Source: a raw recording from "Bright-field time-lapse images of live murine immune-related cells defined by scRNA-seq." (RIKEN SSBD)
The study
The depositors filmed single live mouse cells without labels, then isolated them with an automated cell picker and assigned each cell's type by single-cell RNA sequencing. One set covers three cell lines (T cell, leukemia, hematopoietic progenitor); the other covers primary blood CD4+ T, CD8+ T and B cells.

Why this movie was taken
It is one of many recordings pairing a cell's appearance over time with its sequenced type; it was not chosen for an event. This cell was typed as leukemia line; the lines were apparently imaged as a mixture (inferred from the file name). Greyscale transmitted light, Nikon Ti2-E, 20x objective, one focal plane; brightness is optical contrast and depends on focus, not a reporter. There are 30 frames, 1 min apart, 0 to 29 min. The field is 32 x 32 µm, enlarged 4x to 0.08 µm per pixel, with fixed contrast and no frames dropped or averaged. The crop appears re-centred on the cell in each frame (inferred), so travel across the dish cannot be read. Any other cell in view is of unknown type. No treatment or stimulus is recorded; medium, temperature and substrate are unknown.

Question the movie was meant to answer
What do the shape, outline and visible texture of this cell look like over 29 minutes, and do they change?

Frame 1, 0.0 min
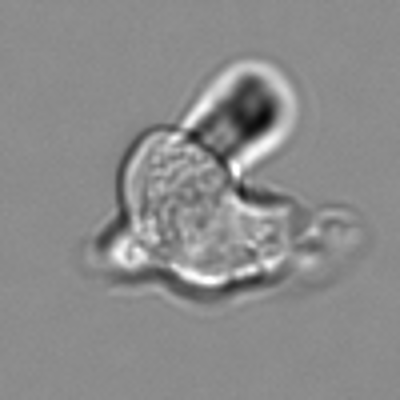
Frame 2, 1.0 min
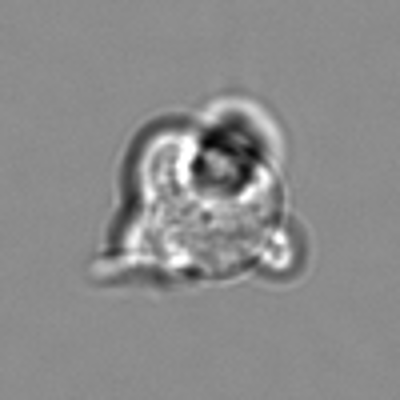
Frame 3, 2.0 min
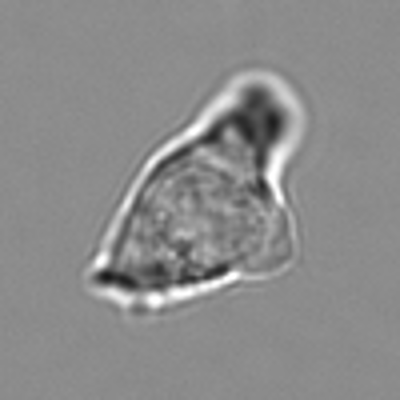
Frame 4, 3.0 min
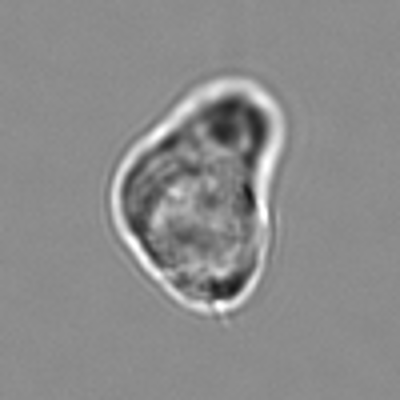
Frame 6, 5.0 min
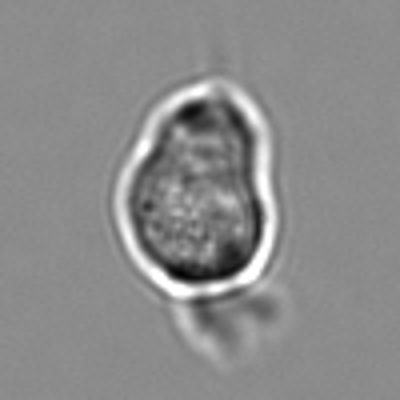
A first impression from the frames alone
The cell may peel off the dish over the first 5 min and begin to re-land front-first at the end. Seen: at 0 min most of the body has a thin, sharp edge with fine texture, while the projection has a thick bright halo. The thin-edged region then shrinks to the lower flank (1-3 min), mainly one low corner (4 min), and is gone by 5 min, when the whole cell is haloed. Thin, sharp structures return at 28-29 min, only at the front (the spike, then thin flap edges and fine granules), while the rear keeps its halo. Because both looks occur in one frame, a global focus drift cannot be the whole cause. Inference: progressive detachment, a loosely held rounded phase in which the body can turn, then new front contact. The notes treat these edges piecemeal as focus changes and do not link them as one attach-detach-reattach sequence. A change in local thickness without adhesion is the main alternative.

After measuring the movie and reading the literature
Sharp cell edges probably mean raised, not attached
In the first two of 30 frames, most of this one leukemia cell's outline lies on the opposite side of focus from its own projection, which more likely means a raised body that then settles than a body peeling off the dish; whether it touched the dish was never measured.

What cannot be tested comes first: these files contain no contact image, z-stack or absolute height, so neither detachment nor attachment was measured.

The first reader noticed something real: parts of this leukemia cell's outline sit at different distances from focus, and the pattern changes early on. But the proposed peel-off and front-first landing is not supported.

At 0 and 1 min, 2 of 30 frames, the outline is mostly inverted, dark outside and bright inside (52% and 66%; 5% at 2 min, at most 12% later). The core is darker than background in all later frames. In those first two frames the projection already has the ordinary bright halo, so body and projection lie on opposite sides of focus.

Which side is up? A simulated cell lit from above shows a bright halo when the focal plane is above it and a dark outer rim when the plane is below it. On that basis haloed parts are low and inverted parts high: the body starts raised and is lower by 3-5 min. Resting round cells support this only in part: 2 of 3 are fully haloed, while a round T-line cell is mostly thin or inverted and changes with time. That cell also shows both signs in 10 of 30 frames, so mixed edges do not identify a tethered cell, and an early focus shift remains a serious rival.

At 28-29 min the front carries a sharp spike and thin flaps by eye, but my outline measure does not separate these frames from their neighbours. A raised front is possible; thin flaps alone may also look sharp.

The reader missed a faint thread leaving the top of the cell, clear in 17 of 30 frames (6-19 except none missing, and 21-23) and beaded in frames 10-11. It lies below focus, perhaps by 4-6 um. Its steady width argues against large focus drift from 5 to 22 min but says nothing about the crucial first minutes, when it is not above background. It could be a retraction fibre, a membrane tether or debris.

The full sequence recurs in 0 of 5 other movies. One leukemia cell, plate8_75, shows a haloed rear with a sharp or inverted front (10 of 30 frames with both signs).

Tail-attached cells whose bodies move freely are known in Dictyostelium (PMC3212573), and HL-60 cells make front sheets that never touch glass (PMC5614560). Nothing here is established as new. The record is silent, and its article could not be opened. A z-stack with interference reflection imaging, and the uncropped field, would decide.

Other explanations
A. Original reading (peel-off, loose phase, front-first re-landing): about 12%. For: the early edge sequence is real. Against: the simulated sign makes sharp and inverted parts higher than haloed parts; 2 of 3 round resting cells look like the supposedly detached phase, though 1 of 3 does not. It would revive if the optical sign were wrong.
B. Focal-plane change in the first 1-3 min combined with a tilted or uneven cell: about 30%, and possibly added to the main explanation. For: a round T-line cell changes edge sign with time and shows both signs in 10 of 30 frames; nothing fixed reports focus in frames 1-5; no other plate-1 movie was available. Against: the projection keeps its haloed sign in frames 1-2; no early transient in plate8_85, plate8_75 or plate3_22, which are other plates.
C. Thickness or local shape only: about 8% for the early frames, but a strong rival for the sharp flaps at 28-29 min. Against it early: thinness weakens a halo, whereas frames 1-2 are reversed.
D. The streak is an image artefact: low. It is one-sided, ends at the cell, tilts and carries beads. A debris fibre is not excluded.

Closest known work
Nearest: PMC3212573 (opened), Van Haastert 2011: 5-10% of wild-type Dictyostelium cells are attached only by the tail while the rest moves freely in suspension and sometimes waves, judged from the tail's focal plane and fixed position. Same: proposed partly attached cell with its body free to change height. Differs: species, no trailing thread in the passages read, and fixed position was seen there but is lost here.
PMC5614560 (opened), Fritz-Laylin 2017: HL-60 cells crawling on glass make free-standing lamellar sheets, some never touching the coverslip. Same: thin front sheets off the surface. Differs: light-sheet imaging, human cells, no whole-body settling in the passages read.
PMC11520405 (opened), PostFocus: immune cells go out of focus in time-lapse because they move; treated as an imaging fault.
PMC12887596 (abstract only): migrasomes on retraction fibres of amoeboid Dictyostelium; a possible parallel to the beaded thread only.
Left as new: nothing established; only an unidentified thread on one cell.

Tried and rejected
Global focus change as sole cause: not enough for frames 1-2, where both signs occur in one frame, but not rejected as a contribution.
Settled round cells as a theory-free height reference: weakened, holds in 2 of 3.
Coexisting signs as a marker of a tethered or polarised cell: rejected, a round T-line cell shows them in 10 of 30 frames.
Classifier for the late sharp front: did not detect it.
Halo width as a height scale: not used; median width of bright segments is 1.2-1.6 um in all main frames.
Thread as a guide to travel: abandoned, no end inside the crop.
Literature check of the optical sign: PMC2760782 had nothing useful in the passages read.
Gain-3 view saturated the background and was not used.
Could processing produce it? Single plane, no averaging or projection, so not from those. Fourfold enlargement and display clipping (maximum 255 in every frame) blur and cap halos but would not reverse their sign. Any unrecorded background filter could add fringes, but would not by itself explain a change of sign between frames. Re-centring removes travel.

